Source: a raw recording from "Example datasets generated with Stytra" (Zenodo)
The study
The archive holds example recordings accompanying Stytra, used to run behavioural protocols in 6-8 dpf zebrafish larvae: closed-loop swimming, eye motion, phototaxis and, here, behaviour with brain imaging.

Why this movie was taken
As an example of imaging synchronised with a behavioural protocol; it was not chosen for what it shows and may be uneventful. One brain plane, optic tectum to hindbrain, of a head-restrained 7 dpf Tg(elavl3:GCaMP6f) larva (pan-neuronal calcium sensor) was scanned by two-photon microscopy. Rostral is up (inferred); left and right are unknown. Left panel: fluorescence, grey. Right: dF/F, black (0) through purple and orange to pale yellow (4 or more); F0 is each pixel's 30th percentile. 242 frames, 0.99 s each, 0-240 s; each averages two scans, then smoothed. Scale uncertain (about 2.3 µm/px inferred; metadata list 1.13 and binning 2). An unseen grating drifts at 10 mm/s (forward per paper, backward per archive) in closed loop (swimming gives visual feedback) at 10-20, 40-50, 130-140, 160-170 s, and open loop (no feedback) at 70-80, 100-110, 190-200, 220-230 s; otherwise static. The tail is out of view; logged swims: about 74-78, 106-110, 133-140, 162-173, 200 s. Streaks along one side edge are probably artefact.

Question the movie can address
Does calcium activity in this plane change with grating motion, feedback condition or swimming, and if so where and when?

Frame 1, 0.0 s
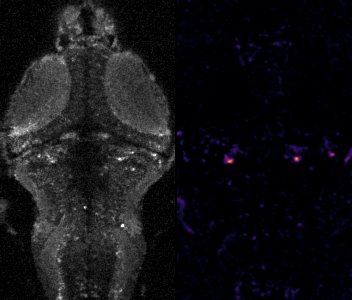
This is the brain of a 7-day-old zebrafish larva cut in one horizontal plane, with GCaMP6f in nearly all neurons. GCaMP6f brightens as calcium enters firing cells, so it reports spiking slowly and indirectly. The paired smooth ovals are probably tectal neuropil, where retinal axons meet tectal dendrites, with the densely packed tectal cell bodies lying medially. Behind the dark midbrain-hindbrain boundary lie the cerebellum and then the hindbrain; the small paired lobes in front are probably dorsal forebrain.

In other larval studies, whole-field motion reaches the pretectum from the retina and drives hindbrain and spinal circuits that make the fish swim with the drift. The cerebellum is thought to help compare expected with actual visual feedback, which closed and open loop here separate.

The grating is now static and no swim is logged, and most of the plane sits near its resting calcium level, tectum included. The exception is two compact foci, roughly mirror-placed in the cerebellar region just behind the boundary, with fainter signal ahead of them and a weaker lateral focus on one side. Small groups of neurons there are probably active without grating motion, either spontaneously or in response to scanning onset; one frame cannot separate these.

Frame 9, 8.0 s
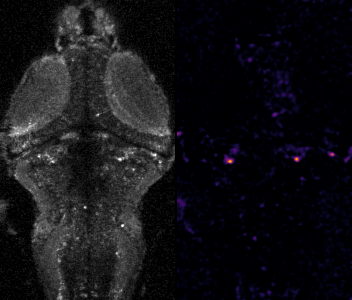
A single neuron in the tectal cell-body layer is probably becoming active on its own, since the grating is still static and no swim is logged. Its thin process toward the neuropil on the same side is faintly traceable from about 3 s, and its soma, near the midline, stands out by 7-8 s. That shape fits a tectal periventricular neuron, whose single neurite carries its dendrites into the neuropil. Its neighbours in the cell layer on that side also rise weakly, while the opposite side stays quieter. In other larvae, tectal neurons often fire in spontaneous local assemblies, which may be happening here. A small shift of tissue through the plane could also bring the cell and its process into view.

The cerebellar-region foci hold almost steady for 8 s. GCaMP6f decays much faster than that, so a brief response to scanning onset now looks unlikely; sustained firing, or a baseline that falls later, fits better.

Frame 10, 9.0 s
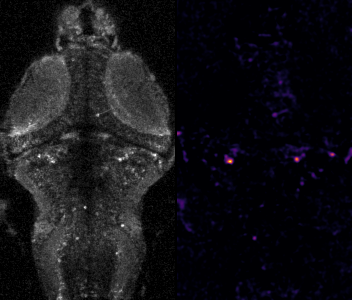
The brain is still in its resting state one second before the grating first moves, so this is a useful pre-stimulus baseline. The tectal neuron keeps its raised calcium, and its process toward the neuropil now stands out more clearly while the soma stays about as bright. That fits continuing activity reaching the neurite, though a slight tissue shift could still contribute.

Behind the cerebellar-region focus on the same side as that neuron, several cell-sized points rise weakly together, with no matching group opposite. They lie among speckled cells, so a small local set of neurons, possibly cerebellar or anterior hindbrain, may be starting to fire. A single frame this faint could also be noise. One hindbrain cell near the midline on the other side is also slightly brighter.

With a static grating and no logged swim, any such firing would be spontaneous. The strong cerebellar-region foci are essentially unchanged.

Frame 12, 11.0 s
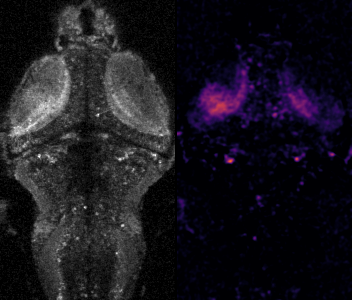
The tectum is responding to the grating, which began drifting at 10 s. Calcium rises in the neuropil on both sides by the 10 s frame and climbs steeply by 11 s; frame smoothing blurs the exact onset. Pan-neuronal GCaMP6f cannot separate retinal axon terminals from tectal dendrites, so the signal probably mixes visual input with the tectum's own response. Activity is strongest in the caudal and medial neuropil and larger on one side, while much of the rostral neuropil stays quiet. Retinotopy could explain this pattern, as could a slightly tilted plane.

By 11 s, scattered cell bodies between the neuropils also brighten, suggesting that periventricular neurons are being recruited. A few hindbrain cells near the midline rise weakly, but no swim is logged, so the feedback loop has not yet changed what the fish sees.

The weak cell group behind one cerebellar-region focus lasted to 10 s, making single-frame noise less likely, then mostly faded. The main foci do not increase with motion.

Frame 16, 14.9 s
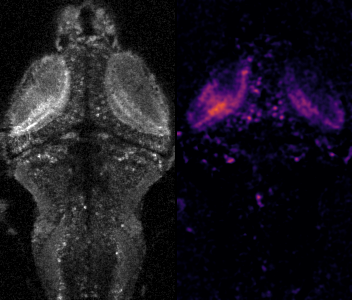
The tectum is holding a sustained response while the grating drifts, rather than giving only a brief signal at motion onset. Neuropil calcium on the stronger side peaks around 12-13 s, then eases slightly, but on both sides activity extends along the caudal margin to the caudolateral edge. By 14.9 s it forms narrower bands parallel to the cell-body border, suggesting that particular synaptic layers stay active. Adaptation of the first responders could explain the easing, and slow GCaMP6f decay blurs the sequence.

Periventricular neurons stand out progressively on both sides of the midline, and the same cell-sized points recur from frame to frame, supporting recruitment over noise. They lag the neuropil, as expected if input is being integrated, though small somatic signals may simply take longer to emerge.

A small near-midline hindbrain group persists and strengthens slightly, but no swim is logged, so its activity cannot be tied to movement. The paired cerebellar-region foci, steady until about 9 s, lose roughly half their signal by 14.9 s. Motion may be suppressing them, since some cerebellar neurons in other larvae fall quiet while a grating moves (PMC6134141), but a high early baseline that happens to settle now is also possible.

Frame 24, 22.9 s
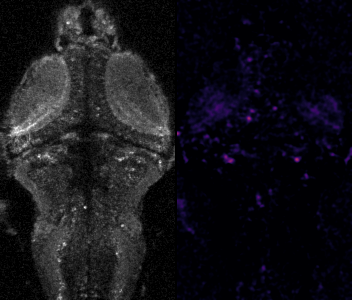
The tectum's response ends with the motion, so ongoing drift was probably sustaining it. While the grating moves, neuropil on the stronger side slowly weakens, particularly along its rostromedial rim, while on the other side activity spreads laterally, narrowing the difference between the two sides. This suggests that the balance of active inputs shifts as some adapt. After the grating stops at 20 s, both neuropils dim sharply by 21.9 s and are only faint by 22.9 s. GCaMP6f decay and smoothing could account for much of that tail, so firing may have stopped faster.

Most periventricular cells fade too, but one near the midline, brightest around 18-20 s, stays clearly raised, as do a few neighbours more weakly. They may keep firing, or simply clear calcium more slowly.

The near-midline hindbrain group outlasts the drift but weakens. The cerebellar-region foci stay low through the drift and regain only a little after it stops, so a settling baseline now fits at least as well as suppression by motion. With no logged swim, closed-loop feedback remains untested.

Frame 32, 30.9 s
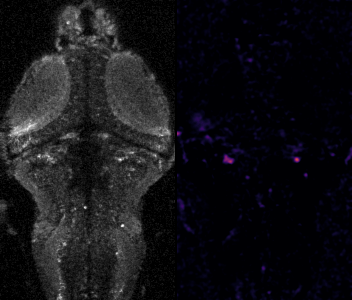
The tectum has returned to rest, and then produces a small local event without any drift. Its motion response dies away in steps: neuropil on one side falls faster, a patch on the other is still visible at 23.9 s, and both are near baseline by 25.9 s. The bright periventricular neuron near the midline holds until 23.9 s, then drops by 25.9 s and is nearly lost by 27.9 s. It probably fired briefly past the stop, or cleared calcium more slowly, rather than staying persistently active.

From 27.9 s a compact patch of caudolateral neuropil brightens on the side where the response lingered, is strongest around 29 s and is weakening by 30.9 s. Because it is new, confined to one side and small, it is not a decay tail. A spontaneously active local assembly or a small eye movement across the static grating could produce it.

The near-midline hindbrain group fades almost completely, so its signal rose and fell with the drift despite no logged swim. The cerebellar-region foci brighten slightly but stay well below their starting level.

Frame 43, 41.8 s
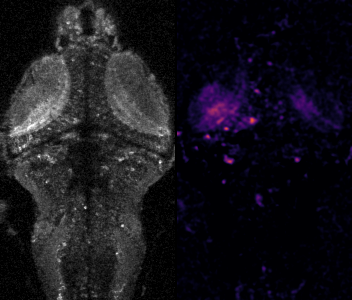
The caudal part of one tectal half becomes active under a static grating, at well under half the strength of the first drift response, and that tectum then responds again when drift resumes at 40 s. By 32.9 s, calcium rises in caudomedial neuropil and adjacent periventricular cells on the side of the earlier patch. The neuropil signal then narrows to bands parallel to the cell-body border, while several somata brighten and persist to 39.8 s. That outlasts GCaMP6f decay, so firing probably continues. A recurrent tectal assembly fits the one-sided, layered pattern and weakens a brief eye movement as sole cause, though a lasting gaze shift remains possible.

By 41.8 s, drift adds a broader response, extending rostrally beyond the bands and into the opposite neuropil, where it is weaker. Ongoing activity may have biased this asymmetry, but the first drift response was also uneven.

The near-midline hindbrain group returns, perhaps starting before drift. The cerebellar-region foci follow neither tectal event. No swim is logged, so closed-loop feedback remains untested.

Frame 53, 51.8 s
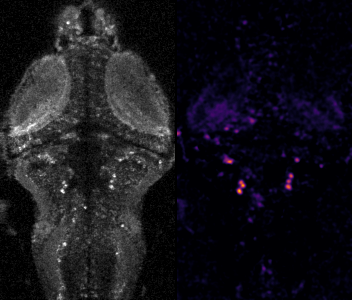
Two matching groups of anterior hindbrain neurons, behind the cerebellar-region foci, become strongly active while the grating drifts. A few cells on each side are faint at 44.8 s, clear by 46.8 s and climb together until 49.8 s. They stay bright at 51.8 s, after the drift has stopped and the tectum has dimmed, so they probably fire past the stop or clear calcium more slowly. Their late, gradual rise suggests accumulating motion drive or a change in arousal, rather than fast visual relay. Locus coeruleus and reticular neurons are candidates, but position alone cannot identify them. No similar pair was noted in the first drift, so spontaneous activation remains possible. With no logged swim, neither movement nor self-generated feedback explains it.

The tectal response spreads along the caudal and lateral neuropil and separates into bands, consistent with activity in distinct synaptic layers. Both sides fall by 51.8 s, again linking the broad response to motion.

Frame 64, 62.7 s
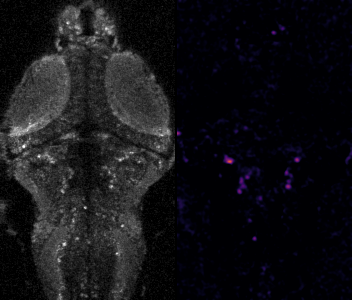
The paired anterior hindbrain groups stay active long after the drift, while the tectum returns to rest. The tectal motion response is nearly gone by 55.8 s, but the hindbrain cells decline slowly and remain raised at 62.7 s, about 13 s after the stop. GCaMP6f decay alone cannot easily explain that, so firing probably continues at a falling rate. From 55.8 s, as the brightest cells fade, weaker neighbours just rostral to them appear on both sides. Activity may be shifting within the population, although a slight change in focal plane could also reveal new cells. A slow arousal-like state fits better than visual relay, but no swim is logged to link it to behaviour.

At 57.8 s, a small tectal assembly probably fires spontaneously under the static grating: a patch of rostromedial neuropil and nearby periventricular cells brighten together, opposite the earlier one-sided event. The neuropil fades first, and the cells are almost quiet by 60.7 s. The cerebellar-region foci persist.

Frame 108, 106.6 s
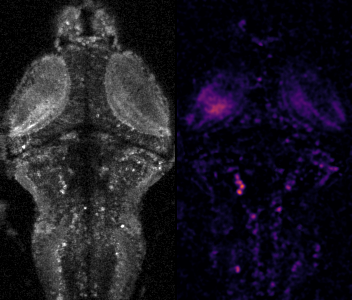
The hindbrain is powerfully recruited during the first logged swimming (about 74-78 s), in open loop. The anterior groups start to rise at 71-73 s, after drift onset but before the medial columns, which join at about 74 s with the swim. Swim-locked medial stripes are known in other larvae, where they included glycinergic neurons (PMC6134141). From 77.7 s, cells and lateral neuropil across the caudal hindbrain surge to about five times resting fluorescence while tissue movement jitters the scan lines there. A vigorous, struggle-like bout with extra premotor and sensory drive is probable; missing visual feedback could contribute.

Tectal neuropil rises a second time during the swim, to nearly twice its early-drift level on both sides, so swim-related input, arousal or eye movement probably adds to visual drive. It is faint by 83.7 s, while hindbrain activity recedes over roughly 15 s. Caudal medial cells outlast the rest, and one near-midline cell stays raised past 100 s.

Drift from 100 s reactivates the tectum by 102.6 s with most hindbrain quiet. The anterior groups stir at 105.6 s, and by 106.6 s, as swimming is logged, they (unequally) and the medial columns return weakly. Because the anterior groups earlier fired without swimming, they are not purely motor.

The cerebellar-region foci collapse between about 76 and 84 s, as the resting hindbrain image also changes. A plane shift caused by the swim probably explains their loss.

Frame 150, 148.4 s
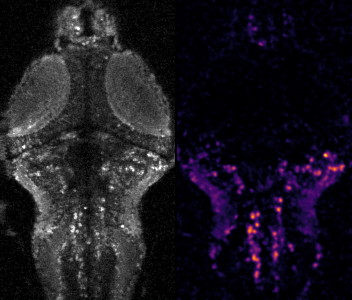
Swimming recruits the hindbrain in much the same pattern whether or not it moves the grating. The open-loop swim at 106-110 s and the closed-loop swim from 133 s bring the anterior groups and medial columns to similar peaks, and neither repeats the caudal surge of the first swim. Missing feedback alone therefore does not explain that surge, though the swims differ in length and vigour is unseen.

Tectal neuropil again climbs during each swim, beyond its early-drift level, unlike the flat or sagging responses to the first two drifts. Swim-related input or arousal probably adds to vision; in other larvae, swims bring mainly brief inhibition to tectal neurons (PMC10667368), so the source is uncertain.

After the swim at 106-110 s, the tectum is quiet by 117.5 s, but medial columns, lateral neuropil and cerebellar-region cells stay active, fading by 129.5 s. A diffuse patch in caudolateral hindbrain appears abruptly on one side at 121 s and fades without drift or logged swimming, so it may be spontaneous or sensory.

Drift from 130 s reactivates both tecta. The anterior groups begin at 132.4 s and stand out at 133.4 s above weak medial columns; all are intense by 136.4-140.4 s. This repeated lead suggests early drive or arousal. After the stop, a caudolateral tectal patch flares on one side near 142 s. By 148.4 s the anterior groups and medial columns have both fallen to about a third of their peaks, while lateral neuropil stays raised.

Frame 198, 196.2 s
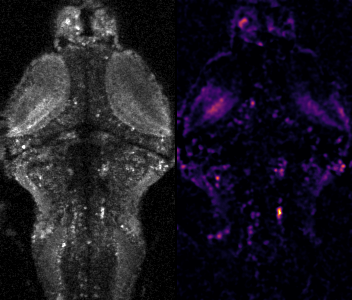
The hindbrain follows swimming more closely than grating motion. During the closed-loop swim logged at 162-173 s, the anterior groups start first, by about 162 s, then medial columns and lateral neuropil strengthen from about 163 s and are brightest around 173 s, after drift stopped at 170 s. By 181.2 s the anterior groups and medial columns have both fallen to roughly a third of their peaks, with slightly more left in one medial column, while lateral neuropil declines more slowly. Their similar decay gives no firm order of switching off.

The tectum stays active at 173.3 s, longer than after the first drift. Swimming-generated feedback or arousal could sustain it, but a spontaneous assembly is also possible, as in the rostromedial neuropil patch at 187-188 s, under a static grating.

Open-loop drift from 190 s then drives both tecta unevenly, while the anterior groups and most medial cells stay quiet without logged swimming. Drift alone is therefore insufficient here. A forebrain focus, probably dorsal telencephalon, rises within about two seconds of this drift and keeps climbing, so motion or arousal reaches it. One near-midline hindbrain focus brightens between 181.2 and 190 s as neighbours fade, so it is not simply clearing calcium; it may be firing independently. Outlines along the brain edge suggest a slight plane shift since the last swim, so these late cells may not all have been in view earlier.

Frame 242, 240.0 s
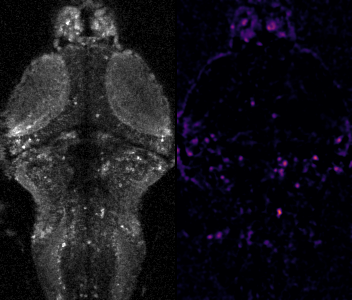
The tectum answers the last open-loop drift without swimming circuits visibly joining in, in contrast to the end of the previous drift. At the brief swim logged at about 200 s, the anterior groups, medial columns and lateral hindbrain rise together within a second or two, reach about a quarter of their long-swim peaks or more, and fade to weak lateral signal by 209 s. Even one short swim therefore recruits the same circuits.

Tectal neuropil falls to near rest by 209 s, apart from a faint one-sided event at 211-212 s under the static grating. By 225.1 s it is strongly active, again unevenly, then it weakens after the stop at 230 s, lasting longest caudolaterally. The anterior groups and medial columns stay quiet with no logged swim, so across the movie the tectum follows motion while broad hindbrain recruitment mainly follows swimming. Feedback condition shows no clear separate effect.

The forebrain focus decays between the last two drifts and climbs again within about a second of drift at 220 s, repeating its earlier response; weaker rises also accompanied several earlier drifts. Motion probably reaches it, directly or through arousal.

Some tectal cells near the midline and cells in the cerebellar region do the opposite: they are low late in each of the last two drifts and brighten between them. Motion may suppress them, as reported for some cerebellar cells (PMC6134141), though few cells and two repeats leave slow spontaneous change possible. The near-midline hindbrain focus weakens only during the last drift.

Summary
The tectum follows visual motion, while the hindbrain mainly follows swimming. The tectum brightens, unevenly between sides, in all eight drifts (e.g. 11.0 s, 41.8 s, 106.6 s), and rises further during the four longer swims. Between drifts it mostly quiets, apart from local, probably spontaneous events (about 28-40, 58, 187 and 211 s).

Visual drive alone did not broadly recruit the hindbrain: the first two drifts evoked no logged swim, though a small near-midline group rose with both and paired anterior groups became active from about 45 s and stayed raised past 60 s. From about 74 s, medial columns, lateral neuropil and caudal hindbrain joined strongly. The kymograph, through one strip of caudal hindbrain, shows large episodes starting near 74, 106, 133 and 162 s and a weak one near 200 s, matching swims rather than drift onsets. Activity outlasted movement, with calcium clearance contributing.

The last drift (220-230 s) drove the tectum and a forebrain focus without visible swimming circuits. A change in internal state could explain why the fish swam mainly mid-movie. The hindbrain plane shifted slightly at the first swim, so cells seen before and after are not securely the same.

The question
Partly answered. Motion dependence is clear in the tectum (11.0, 41.8 and 106.6 s against 0.0 and 240.0 s). Swimming dependence is clear in the caudal hindbrain: it is nearly silent through both early drifts, then rises within one to two seconds of logged swims, which began 2-6 s after drift onset in the four large episodes. Longer swims give longer episodes. Tectal neuropil grew about 1.2-2.2 times between early and late drift in the four trials with longer swims, but stayed at 0.7-1.1 times in the other four; swim-related input, arousal or eye movement could add to vision.

No feedback effect is resolved. The open-loop swim at 106 s and the closed-loop swims at 133 and 162 s reached similar hindbrain peaks, but swim lengths and vigour differ and the brightest cells saturate the display. Every swim accompanied or closely followed drift, so swimming without motion was never tested, and signals cannot be assigned as motor commands rather than sensory consequences.

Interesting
1. The anterior hindbrain groups fire without swimming at about 45-62 s and start about one to two seconds before the medial columns in the four long swims, then decline at a similar rate to them. They may accumulate motion evidence, as anterior-hindbrain neurons do in other larvae (PMC12963418), or signal arousal. Moderately sure of the lead, unsure of identity, since they stayed quiet in the first and last drifts. Test with noradrenergic or other cell-type labels, graded motion strength and ablation.

2. The first swim ends in a caudal hindbrain surge, in lateral neuropil as well as cells, to about five times resting fluorescence; later swims reach less than twice in the same neuropil although some were longer. Visible jitter suggests a vigorous, struggle-like bout; novelty is another possibility. Sure of the surge, unsure of the cause, because the plane also shifted. Test with tail kinematics, volumetric imaging and a calcium-independent reference label.

3. Local tectal assemblies become active under a static grating, and one preceded the uneven 40 s response on the same side. Ongoing activity may bias visual responses. Moderately sure they occur, unsure of the bias, since the first response was also uneven. Test with many trials, eye tracking and darkness.

